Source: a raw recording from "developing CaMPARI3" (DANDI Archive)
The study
CaMPARI is a fluorescent calcium sensor that violet light converts permanently from green to red while calcium is high. It also dims reversibly when it binds calcium, so its sign is opposite to GCaMP. To develop CaMPARI3, the authors expressed CaMPARI1 and candidate variants in mice with viral vectors and compared them by two-photon imaging of the living visual cortex.

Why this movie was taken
It is one of many recordings for that comparison, here of CaMPARI1 delivered by local AAV injection (mouse C5, P60, primary visual cortex, 165 µm deep by the recording's name, 950 nm excitation). Whether stimuli were shown is not stated, and no violet-light time is given for this clip. Left: fluorescence, fixed contrast. Right: same area, showing the fall below each pixel's 85th percentile in noise units, so dimming is white. Clip 0 to 39.73 s, 150 frames, each averaging 8 raw frames (raw 7620-8819 of 9640), smoothed in time (0.40 s) and space; central 492x492 px; scale not recorded. The excerpt was placed to include the clearest local dip in the authors' traces, so it is not a random sample. Motion and bleaching are uncorrected; faint mottle is noise, and tissue movement, stray light or vessel shadows can also show.

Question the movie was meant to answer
Does CaMPARI1 fluorescence change over time in this field, where and when, and can any change be told from noise or movement?

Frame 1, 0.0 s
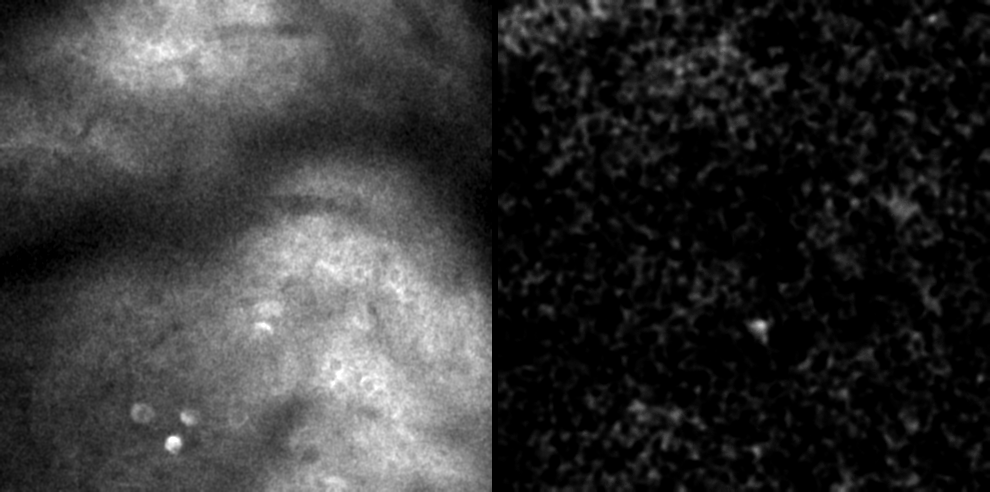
These are neurons of the mouse primary visual cortex, probably upper layer 2/3 at 165 µm, made to express CaMPARI1 by local AAV injection. When a neuron fires, calcium enters through voltage-gated channels, and pumps and exchangers then clear it. Calcium-bound CaMPARI1 dims reversibly, so activity should appear as a transient loss of fluorescence. The purified sensor releases calcium slowly, at about 0.3 per second (PMC6202339), so recovery may lag the calcium itself. Violet conversion is a separate, permanent step, and none is indicated here. The recording asks whether single cells dim enough to stand out from noise.

Sensor fills the neuropil, the felt of dendrites and axons, and several somata within it appear as rings because CaMPARI1 is largely kept out of the nucleus. A few compact cells are much brighter, and the brightest looks filled, perhaps from heavy expression or poor health. Dark bands crossing the tissue are probably shadows of overlying blood vessels.

The tissue starts weakly dimmed, about 2 to 5% below its upper level and most in the upper neuropil. One bright, crescent-shaped cell near the centre is further down, by about 9%, and makes the compact spot in the dimming map. Raised calcium could explain this, but so could a slight shift of such a sharp-edged cell; one frame cannot decide.

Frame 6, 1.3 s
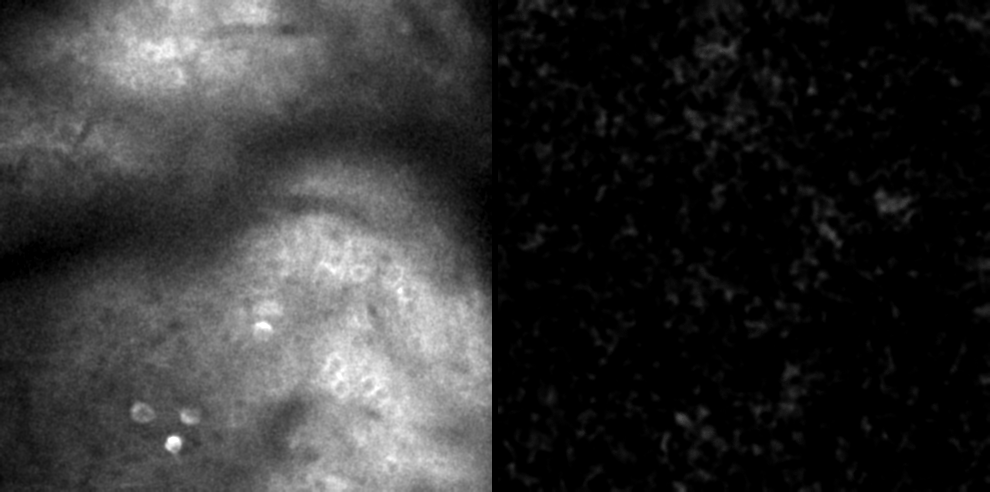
The crescent-shaped cell returns toward its own upper fluorescence level in little more than a second. Its loss shrinks from about 9% to 5% by 1.1 s, and its spot in the dimming map is nearly gone. A neuron clearing calcium would brighten as CaMPARI1 unbinds, although this is quick for a sensor whose purified form takes over 2 s to release half its calcium (PMC6202339); warm tissue may speed it. The cap also seems to fill out, but its bright part is clipped in the display, so brightening alone would widen it. The loss stays centred on the cap, which argues against a large sideways displacement.

Other tissue recovers over the same second. Most neuropil gains 1 to 4% and a ring cell in the lower cluster brightens by a few per cent, so the recovery is shared. Shared activity in axons and dendrites, a change in overlying blood, or a slight shift of the cortex could each do this.

No neuron begins a clear new dip.

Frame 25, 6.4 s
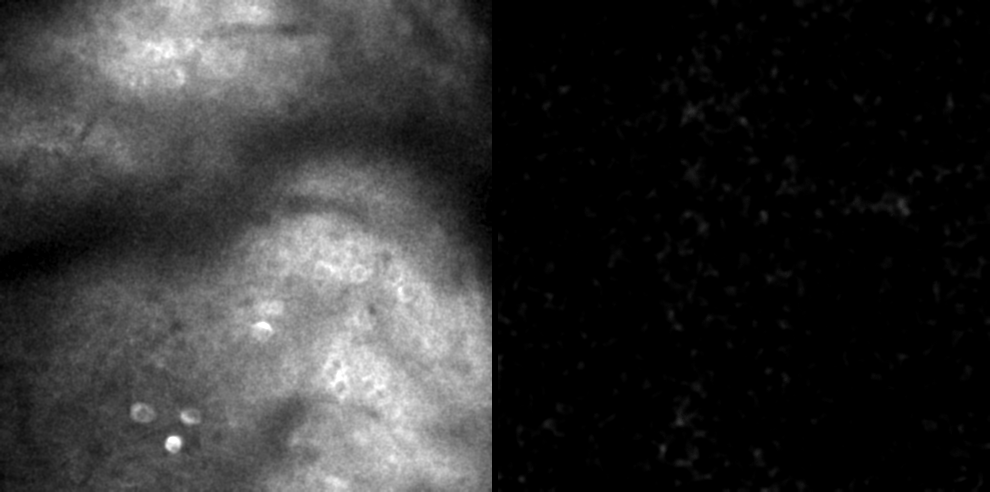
The crescent-shaped cell dims a second time and recovers, together with much of the tissue around it. Weak dimming spreads through the neuropil by 2.9 s, persists at 3.7 s and then subsides until the map is almost empty at 6.4 s. The cell falls by about 9% at 3.2 s, when most neuropil is 1 to 5% down, and regains most of that by 6.4 s, with a faint spot still present at 5.6 s.

A shared rise in neuropil calcium could do this, since axons and dendrites often fire together. Overlying blood is another possibility: in mouse visual cortex, gratings lower even calcium-insensitive GFP fluorescence (PMC12119086). The cortex also shifts sideways in step with the dimming, but by only about a hundredth of a soma width. The cap's apparent thinning follows largely from dimming of a clipped cell and does not settle the cause.

A patch beside the curved vessel shadow stays weakly dim for most of the interval, perhaps because the vessel's width or position changes. A patch in the upper neuropil dims by about 8% around 3.2 to 4.8 s and lies on a faint ring-shaped soma. That neuron may have responded, but it dims along with the field.

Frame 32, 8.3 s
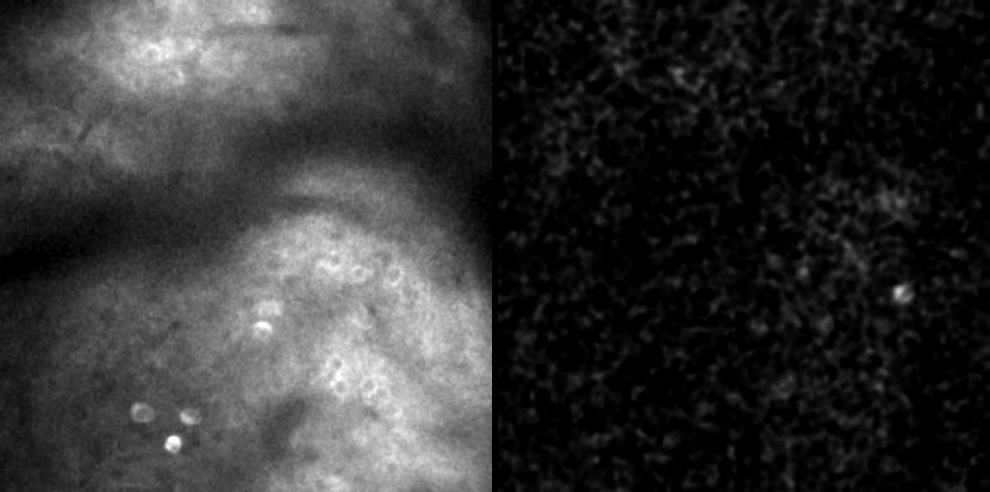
One neuron on the flank of the bright ring-cell group begins the best candidate calcium response so far. Its soma, a bright ring at 6.4 s, loses fluorescence: a compact, soma-sized spot is absent from the dimming map at 7.7 s, faint at 8.0 s and the strongest signal in the field at 8.3 s, when the soma is about 9% dimmer relative to its surroundings. If the cell fired a burst, calcium would enter quickly and bind CaMPARI1, giving this abrupt, cell-restricted dimming.

The neuropil starts earlier and changes more slowly, dimming weakly and widely from about 7 s. Shared synaptic activity could cause that, as could blood volume or slight movement. But the adjoining ring-shaped soma, about one soma width away, dims no more than the neuropil around it, and the flank neuron itself did not dim at 3.2 s when the field fell by a similar amount. These comparisons favour a change confined to this cell. Movement along the depth axis, which could affect one soma more than another, remains possible.

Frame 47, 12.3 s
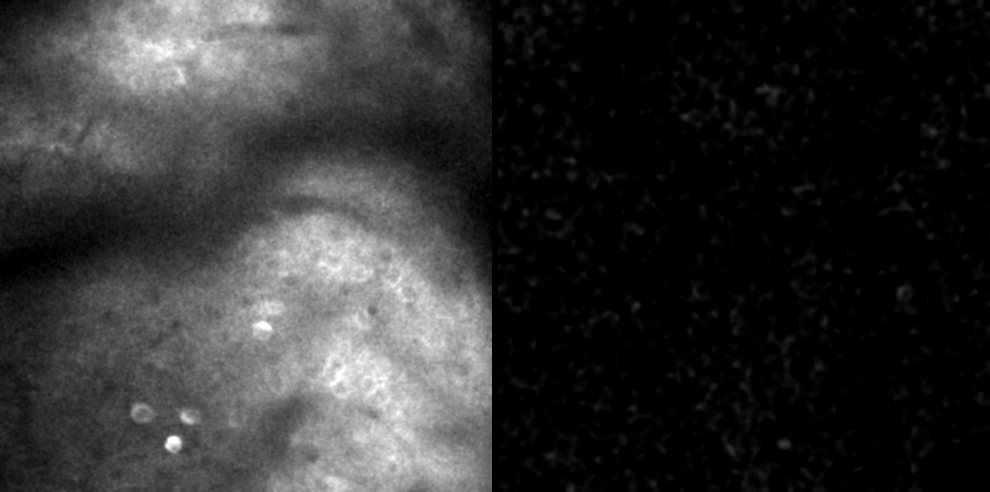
The flank neuron holds its dip and then mostly recovers, which strengthens the case for a calcium response. Its soma stays about 12% below its surroundings from 9.1 to 10.4 s, is about one third recovered at 10.9 s and two thirds recovered by 12.3 s, when only a faint ring remains in the map. A train of spikes could hold calcium up for that long. The gradual return would then combine calcium clearance with the slow release of calcium by CaMPARI1, and the residual ring suits sensor in the cytoplasm around the nucleus.

Specificity argues against movement more than timing does. The field brightens over the same two seconds, so the recovery is partly shared, but at the depth of the dip neighbouring ring somata lose only about as much as the neuropil, roughly 2 to 4%, while this cell loses about 15%. The field was nearly as dim at 0 and 3.2 s without any extra loss here.

The ring-shaped soma in the upper neuropil dims again, most clearly at 9.1 to 10.1 s, and fades from the map by about 12 s. Its loss is smaller relative to its surroundings, which dim too, so it is a weaker candidate.

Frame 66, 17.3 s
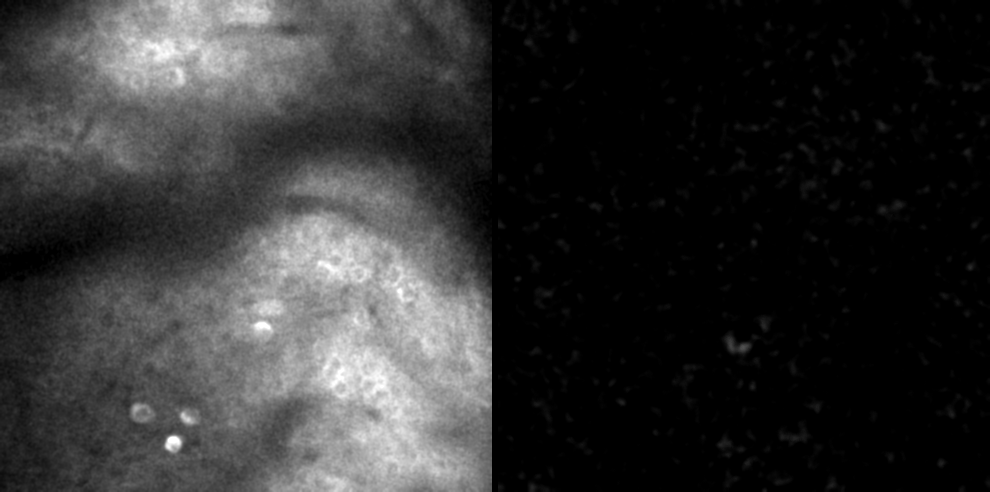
The flank neuron finishes its return to rest and stays there, which suits the calcium reading of its dip. Its residual ring in the dimming map is almost gone by 13.1 s, although the soma is still about 3% below its surroundings and closes that gap only by about 17 s. A slow tail is expected from a sensor that releases calcium slowly. By 17.3 s the soma is again a crisp bright ring.

Neuropil dims weakly on the flank side from 14.9 s, more widely at 15.7 s, and mostly recovers by 16.5 s. Shared activity in axons and dendrites, blood volume or slight movement could explain it. The flank neuron falls no further than the tissue around it, so a weak local dimming of this kind does not by itself produce its large, cell-restricted loss.

At 17.3 s a small patch dims by about 6% just beside the crescent-shaped cell, with a fainter spot at the cell itself. The patch has no clear soma outline, so movement or local neurite calcium both remain possible.

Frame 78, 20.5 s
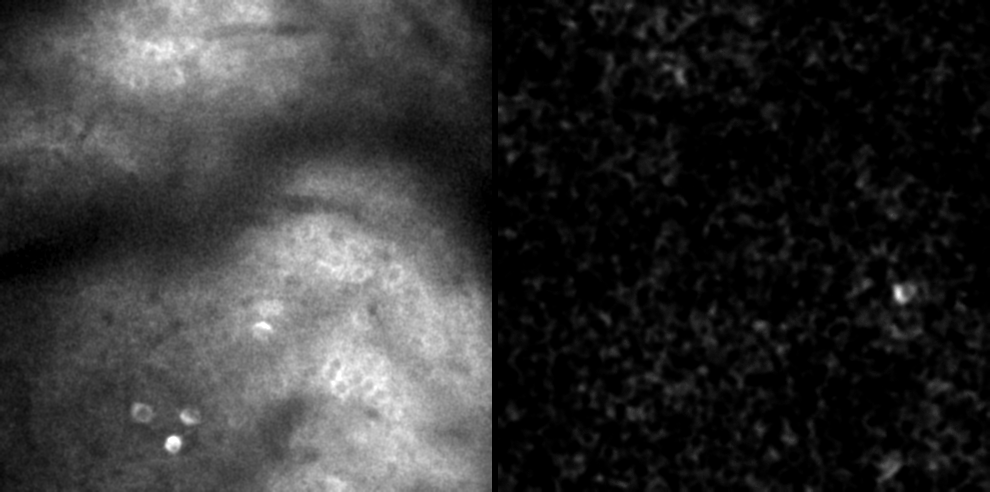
The flank neuron begins a second candidate calcium response about 12 s after its first. Its soma is a bright ring through the quiet stretch around 18.4 to 19.5 s, then shows weak dimming at 20.0 s and becomes the strongest signal in the field at 20.5 s, about 9% below its surroundings, when its ring has faded from view. Renewed spiking could let in enough calcium to dim CaMPARI1 this abruptly in the same cell.

The surroundings repeat too. Neuropil dims weakly and widely from 20.0 s, and the ring-shaped soma in the upper neuropil, clear until then, fades and dims with it, as in the first episode. Either a shared burst of cortical activity recruits both neurons, or the same change in blood or tissue position recurs. The crescent-shaped cell dims too, in step with the field. Yet the ring-shaped soma next to the flank neuron again dims no more than the neuropil, so whatever recurs acts on particular cells; recovery timing should help.

The small patch beside the crescent cell fades by 18.4 s without developing into a response.

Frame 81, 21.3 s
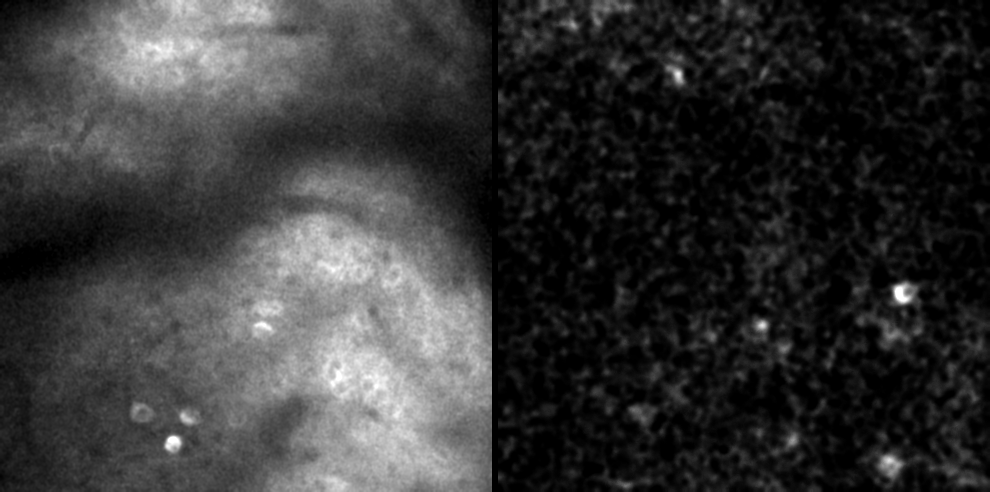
The flank neuron's second dip deepens and then levels off, as expected if continued spiking holds calcium high while pumps and exchangers work against the influx. Its soma, already strongly dimmed at 20.5 s, falls to about 14% below its surroundings by 21.3 s. The loss forms a lopsided ring with a weaker centre, matching sensor in the cytoplasm around the nucleus. However, a ring-shaped soma leaving focus could give the same pattern, so shape alone does not settle the cause.

Other sites follow. A faint arc beside this neuron thickens, the ring-shaped soma in the upper neuropil dims further, and a compact patch lower on the same flank becomes soma-sized. That patch lies on a faint dark, nucleus-like centre under a brighter arc, so it is probably a soma too. Neuropil dimming also spreads, and the crescent-shaped cell dims with it. Shared cortical activity could recruit these cells together, but blood volume or a small shift could dim the field as well; the tissue moves sideways by about a hundredth of a soma width meanwhile. The flank neuron's earlier, stronger dip keeps it the best calcium candidate; the later sites are weaker.

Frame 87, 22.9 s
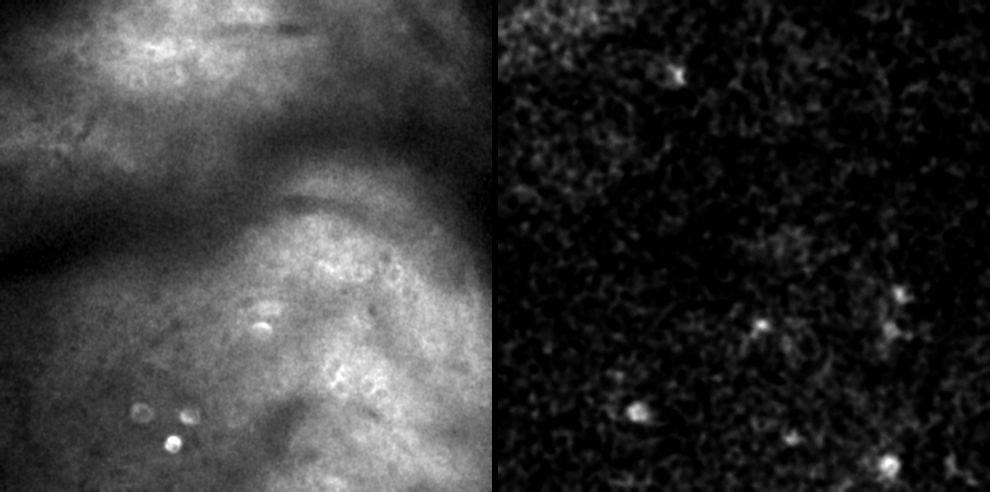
The flank neuron recovers partway from its second dip while other sites stay dim or deepen, so the change differs from cell to cell. It is deepest at 21.6 s, about 14% below its surroundings, narrows to a partial ring in the map by 22.1 s and is still about 8% down at 22.9 s. It has regained about half its loss in 1.3 s, a pace resembling its first recovery and plausible for falling calcium read through a slowly unbinding sensor.

The crescent-shaped cell instead reaches its strongest dimming around 21.9 to 22.4 s, slightly after the flank neuron turns. One uniform tissue shift would not easily give these different courses, though cells at different depths can respond differently.

In the lower cluster, a ring cell dims increasingly through 22.9 s, losing about a third of its brightness above background while its two bright neighbours change little. Rim and nuclear region fade in proportion, as expected if calcium dims the sensor throughout the soma, but a cell slipping out of focus could fade in the same way. The lower-flank patch stays strongly dimmed as some neuropil recovers, so it may be a separate calcium response; its recovery will be informative.

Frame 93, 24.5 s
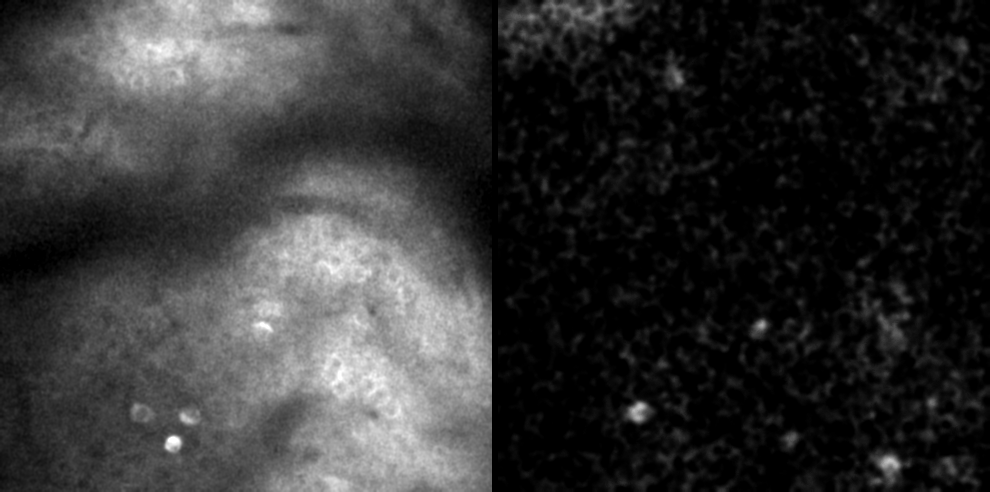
The ring cell in the lower cluster reaches the depth of its dip and becomes the strongest signal in the field, while the flank neuron's recovery pauses and then resumes. The ring cell has lost nearly 40% of its brightness above background at 23.5 s and has begun to recover by 24.5 s. Its loss follows the bright cytoplasmic ring and its neighbours hardly dim, so calcium is a fair explanation, although the cell turns together with the tissue.

Neuropil dims again at 23.5 s, to about 3 to 6% below rest, and then eases. The flank neuron holds at about 7 to 8% below its surroundings from 22.9 to 23.5 s before falling to about 3% by 24.5 s, where its spot dissolves into diffuse dimming. Renewed light spiking or the shared change could cause that pause.

The lower-flank patch also recovers only partly: it stays strong to about 23.5 s and is reduced but clear at 24.5 s. A longer burst could do this, yet the ring cell follows a similar course, so a shared cause remains possible. The upper ring-shaped soma and the crescent-shaped cell ease gradually over the same second. No new site begins a response.

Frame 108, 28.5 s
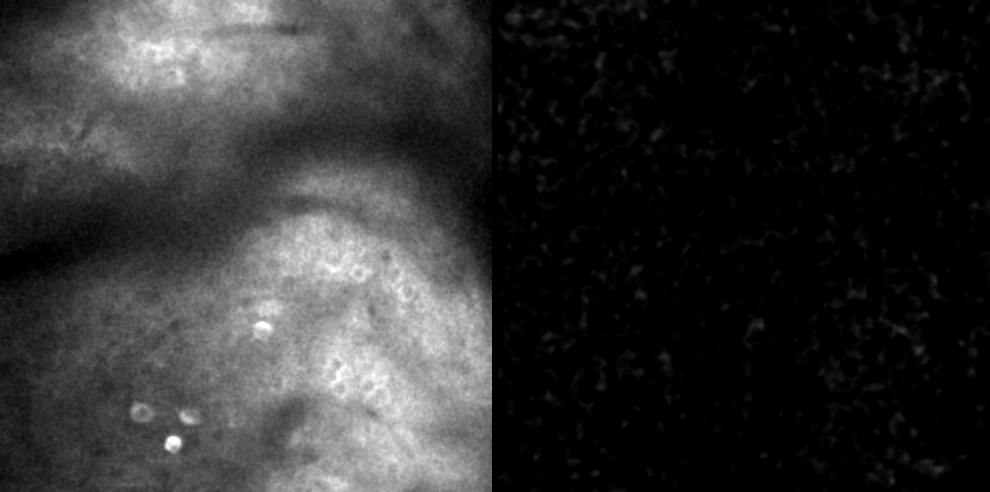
The labelled neurons return nearly together to their resting fluorescence, and the field goes quiet without a new soma response. The ring cell in the lower cluster, the crescent-shaped cell and the lower-flank patch are all still dimmed at 25.1 s; the first two are nearly gone from the dimming map by 25.9 s, while the patch lags by about half a second and fades by 26.7 s. The ring cell regains most of its remaining loss within about a second, roughly five times faster than purified CaMPARI1 releases calcium (PMC6202339). Warm tissue should speed the sensor, but so abrupt a finish, shared with its neighbours, suggests that movement or another shared change contributed. The lower-flank patch's small lag leaves it slightly better as a separate calcium response.

The flank neuron's diffuse residue also shrinks to about 1% by 26.7 s and gives no new dip. Its gradual decline, similar after both dips, remains the better evidence for calcium.

Neuropil dims very weakly around 27.7 s, by about 2%, with a faint spot at the crescent cell, and subsides by 28.5 s, too little to separate from noise or slight movement.

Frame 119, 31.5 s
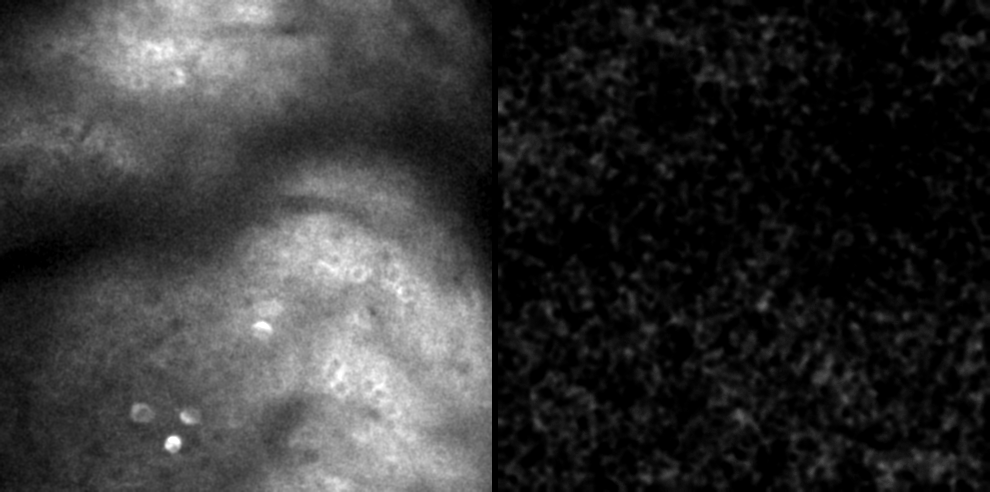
The neuropil dims broadly but weakly at the end of an otherwise quiet stretch, and no neuron gives a clear response. From 29.1 to 30.4 s the map is almost empty, so most of the tissue sits near its upper fluorescence level; diffuse dimming then appears at 30.9 s and strengthens by 31.5 s, to about 2 to 5% and most on the lower flank. Many axons and dendrites taking up calcium together could produce this, but so could slight movement, more overlying blood or a shared change in detected light.

The crescent-shaped cell is at its fullest at 29.3 to 29.9 s, as bright as in its best earlier frames, and begins to dim only as the neuropil does. Its dimming has so far accompanied that of the wider tissue, which makes it a poor independent witness for either movement or calcium.

A faint patch appears from about 30.4 s at the paler oval cell next to the crescent cell, but barely exceeds its surroundings. The flank neuron shows no distinct spot, although similar neuropil dimming accompanied both its earlier dips; whether it joins in will be informative.

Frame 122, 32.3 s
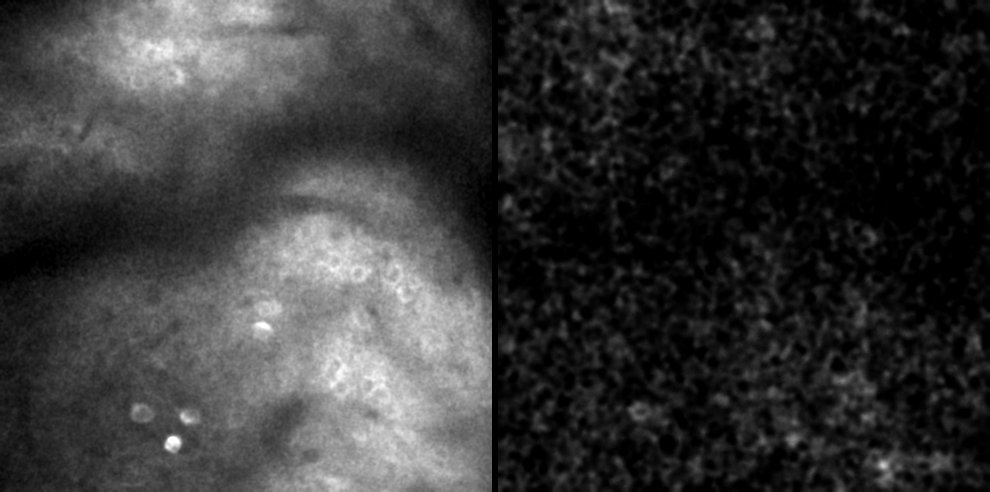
The neuropil keeps dimming through 32.3 s, to about 3 to 5% below rest and most clearly around the lower ring-cell group and lower flank, but there is still no convincing calcium response from a single neuron. Shared calcium entry into axons and dendrites remains possible. The brightest cell in the lower cluster stays near its upper level while its surroundings dim, which argues against a uniform fall in detected light.

The ring cell in that cluster dims progressively, from a faint trace at 31.7 s to a clear ring by 32.0 s that persists at 32.3 s. Calcium in the cytoplasm around its nucleus could produce this shape. However, the tissue is again shifting sideways by about a hundredth of a soma width and the field is dimming with it, so a small depth change could contribute. A compact patch low on the flank also strengthens, at the site that dimmed around 22 s.

The faint patch at the oval cell beside the crescent-shaped cell fades into the general dimming. The flank neuron gives no distinct spot, so broad neuropil dimming does not always bring its response.

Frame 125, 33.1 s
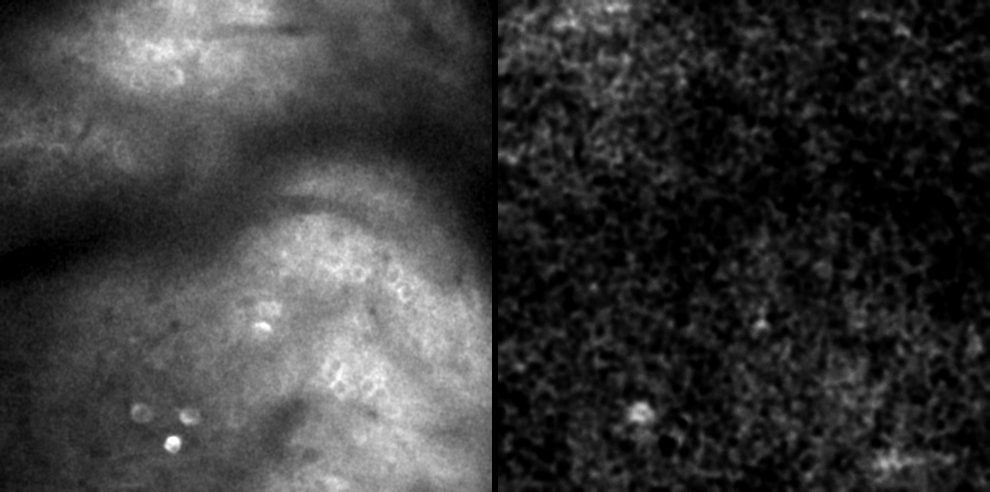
The ring cell in the lower cluster becomes the strongest dimming signal in the field, and either calcium or a depth change could be responsible. Its loss grows steadily from a faint ring at 32.3 s to a bright, nearly filled spot at 33.1 s, when about 30% of its brightness above background is gone. Rim and nuclear region fade in the same proportion and the loss follows the cell's resting profile, as expected if CaMPARI1 dims throughout the soma; the thick optical section includes cytoplasm above and below the nucleus. A cell leaving focus could fade similarly. The slow ramp, over more than a second and in step with the field, is less like a burst than the flank neuron's onsets.

The crescent-shaped cell also dims, with a small spot at its cap from 32.8 s. The brightest cell nearby still stays near its upper level, so a uniform loss of light remains unlikely.

Upper neuropil dims strongly too, by about 7% in its darkest-mapped corner, which shared synaptic activity, blood volume or a shift could cause. The lower-flank patch spreads into a streak. The flank neuron still shows no clear dip.

